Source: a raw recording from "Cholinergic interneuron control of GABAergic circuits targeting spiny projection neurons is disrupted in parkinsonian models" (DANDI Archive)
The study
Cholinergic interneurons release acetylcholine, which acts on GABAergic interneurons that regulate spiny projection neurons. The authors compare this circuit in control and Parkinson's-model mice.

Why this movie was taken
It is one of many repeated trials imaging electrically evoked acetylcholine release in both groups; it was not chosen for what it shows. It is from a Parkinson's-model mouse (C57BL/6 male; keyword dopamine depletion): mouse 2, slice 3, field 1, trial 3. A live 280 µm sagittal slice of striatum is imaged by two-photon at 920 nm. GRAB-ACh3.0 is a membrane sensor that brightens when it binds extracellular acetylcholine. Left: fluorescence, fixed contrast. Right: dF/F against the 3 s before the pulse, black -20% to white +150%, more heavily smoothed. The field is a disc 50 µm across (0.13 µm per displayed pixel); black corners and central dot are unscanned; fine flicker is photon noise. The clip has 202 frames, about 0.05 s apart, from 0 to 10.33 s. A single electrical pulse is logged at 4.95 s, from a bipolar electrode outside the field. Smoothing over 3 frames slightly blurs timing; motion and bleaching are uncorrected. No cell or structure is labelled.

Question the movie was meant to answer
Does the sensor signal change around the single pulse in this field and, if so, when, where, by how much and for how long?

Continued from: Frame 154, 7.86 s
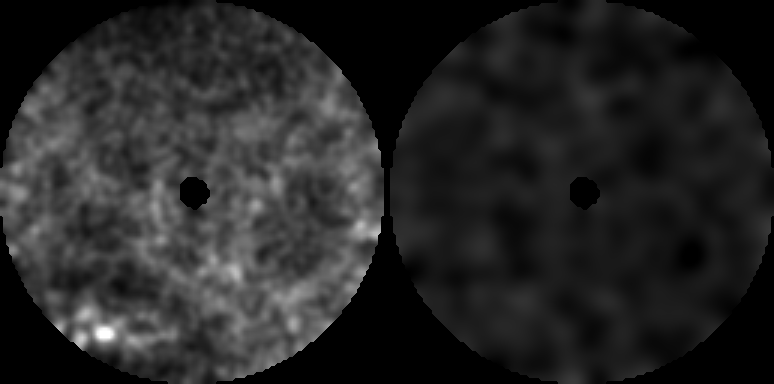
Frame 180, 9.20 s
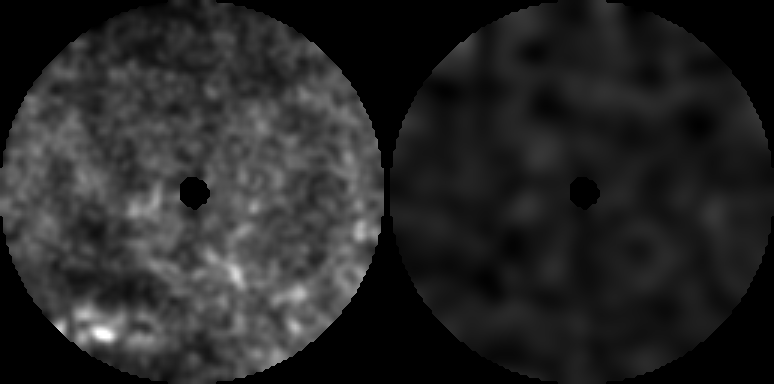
The striatal neuropil remains at acetylcholine rest through about 4.25 s after the pulse, with no second synchronous release. GRAB-ACh3.0 stays within a few percent of its pre-pulse level in the formerly strong and weak regions alike, as expected if the evoked transmitter was cleared and tonic release and breakdown are again in balance.

The dip over the clearest probable cell body at 7.86 s is gone by 8.07 s, supporting noise. A faint rise at 8.74 s, in tissue with low raw fluorescence, has a weaker, slightly displaced counterpart at 8.99 s and none by 9.20 s. A tiny spontaneous release could do this, but its amplitude matches the surrounding flicker, so noise is likelier.

The field average stays about 2-3% below its pre-pulse reference. This fits the slow slide already under way before the pulse, and tissue that never responded loses about 5%, so bleaching remains a better explanation than a delayed cholinergic pause. The probable cell bodies and brightest spot hold their places, so loss of the field does not explain the return to baseline.

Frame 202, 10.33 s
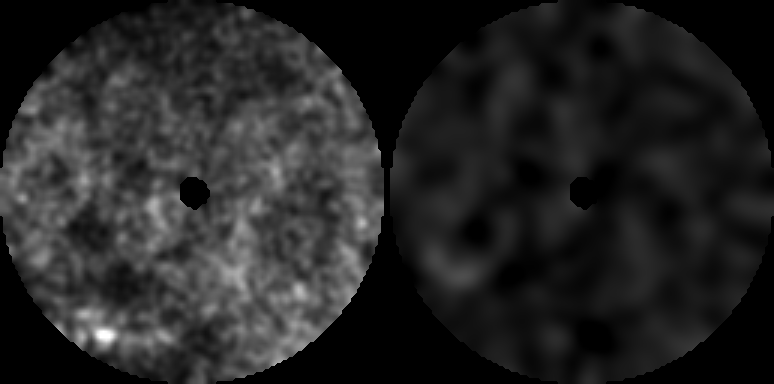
The striatal neuropil ends the recording at acetylcholine rest, with no second synchronous release by 5.4 s after the pulse. GRAB-ACh3.0 has slid to about 4% below its pre-pulse reference, but along the same gentle slope as before the pulse and just as much in unresponsive tissue, so bleaching explains it and a delayed cholinergic pause gains no support. At 10.33 s a faint arc appears beside dim tissue with a dip next to it. Rises and dips sharpen together across the field, probably because smoothing has fewer frames to average at the clip's end, so local release is unlikely.

This field therefore shows one evoked transient: a rise within about 0.1 s to 56% dF/F on average and roughly 80-90% in the strongest neuropil, half-decay near 0.28 s, and loss of the field-wide signal by about 1.8 s after the pulse. Cholinergic axons here can still release acetylcholine in this Parkinson's-model slice. Its decay is about twice as slow as in some other fields, but Parkinson's-model fields differ among themselves, so one trial cannot show whether release or clearance is altered, nor how the GABAergic interneurons respond.

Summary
Cholinergic interneuron axons pervade striatal neuropil and release acetylcholine, which diffusion and acetylcholinesterase remove. GRAB-ACh3.0 reports the transmitter reaching sensor-bearing membrane. Until about 4.83 s the tissue rested: small dF/F patches came and went like photon noise, though steady tone or tiny release would be invisible. At 4.93-4.99 s acetylcholine rose across most of the field. The centre led the rim by about a frame, but it does so in control and Parkinson's-model recordings alike, so scan order probably explains this better than a travelling front; one pulse excited many axons at once. The field average peaked at 56% dF/F at 5.04 s, with 80-90% in the strongest neuropil and about 45% around the centre, while a strip near the brightest spot stayed near zero. The signal halved by about 5.32 s, could barely be seen locally after 6.37 s, and left the field average by about 6.7-6.9 s. It had no second wave, suggesting one burst of release followed by clearance and sensor unbinding. Acetylcholine then stayed near its resting level to 10.33 s, apart from a slow slide that fits bleaching.

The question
Yes. This trial clearly answers whether, roughly when, by how much and for how long the signal changed, and partly answers where. Frames at 4.88, 4.93, 4.99 and 5.04 s show the rise, 5.09-6.53 s the decay, and 6.73-10.33 s the return to baseline. The response began within about a frame of the pulse, peaked within 0.1 s (probably within 0.05 s around the centre), halved about 0.28 s after the peak and outlasted the pulse by about 1.8 s. Most neuropil responded, unevenly. Three-frame smoothing carries the onset back to 4.88 s and lowers the peak. Fluorescence falls about 0.6-0.8% per second both before and after the pulse, so the final 4% deficit is probably bleaching and not a loss of tone. One trial cannot show whether release is altered in this model or exclude a coincident spontaneous volley.

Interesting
1. A strip roughly 20 by 12 µm near the brightest spot stayed close to zero through the peak, although its resting fluorescence is as high as elsewhere. Autofluorescence, or sensor inside a cell or bundle where acetylcholine cannot act, fits better than an empty vessel; a lack of cholinergic terminals is also possible. I am fairly sure it responds less, but unsure why. Apply acetylcholine to test sensor responsiveness, then stain for ChAT or VAChT and structural markers.

2. Neuropil farthest from that spot had about twice the dF/F of tissue around the centre, but its resting fluorescence was a third lower and its absolute brightening only about a fifth greater. Uneven background or sensor expression may therefore explain much of the contrast, with uneven release a smaller part. I am moderately sure of this. Repeat trials with the field shifted and the electrode moved, normalising to saturating acetylcholine.

3. The signal decayed about twice as slowly as in two control fields and one other Parkinson's-model field, which halved in about 0.15 s. Sensor unbinding alone is therefore unlikely to set the pace here; slower clearance or delayed release may contribute, and an acetylcholinesterase inhibitor does prolong such signals in striatal slices (PMC13449880). Parkinson's-model fields differ among themselves, so I would not attribute this to the model. Compare decay across many fields, with temperature and sensor expression matched, before and after blocking the enzyme.

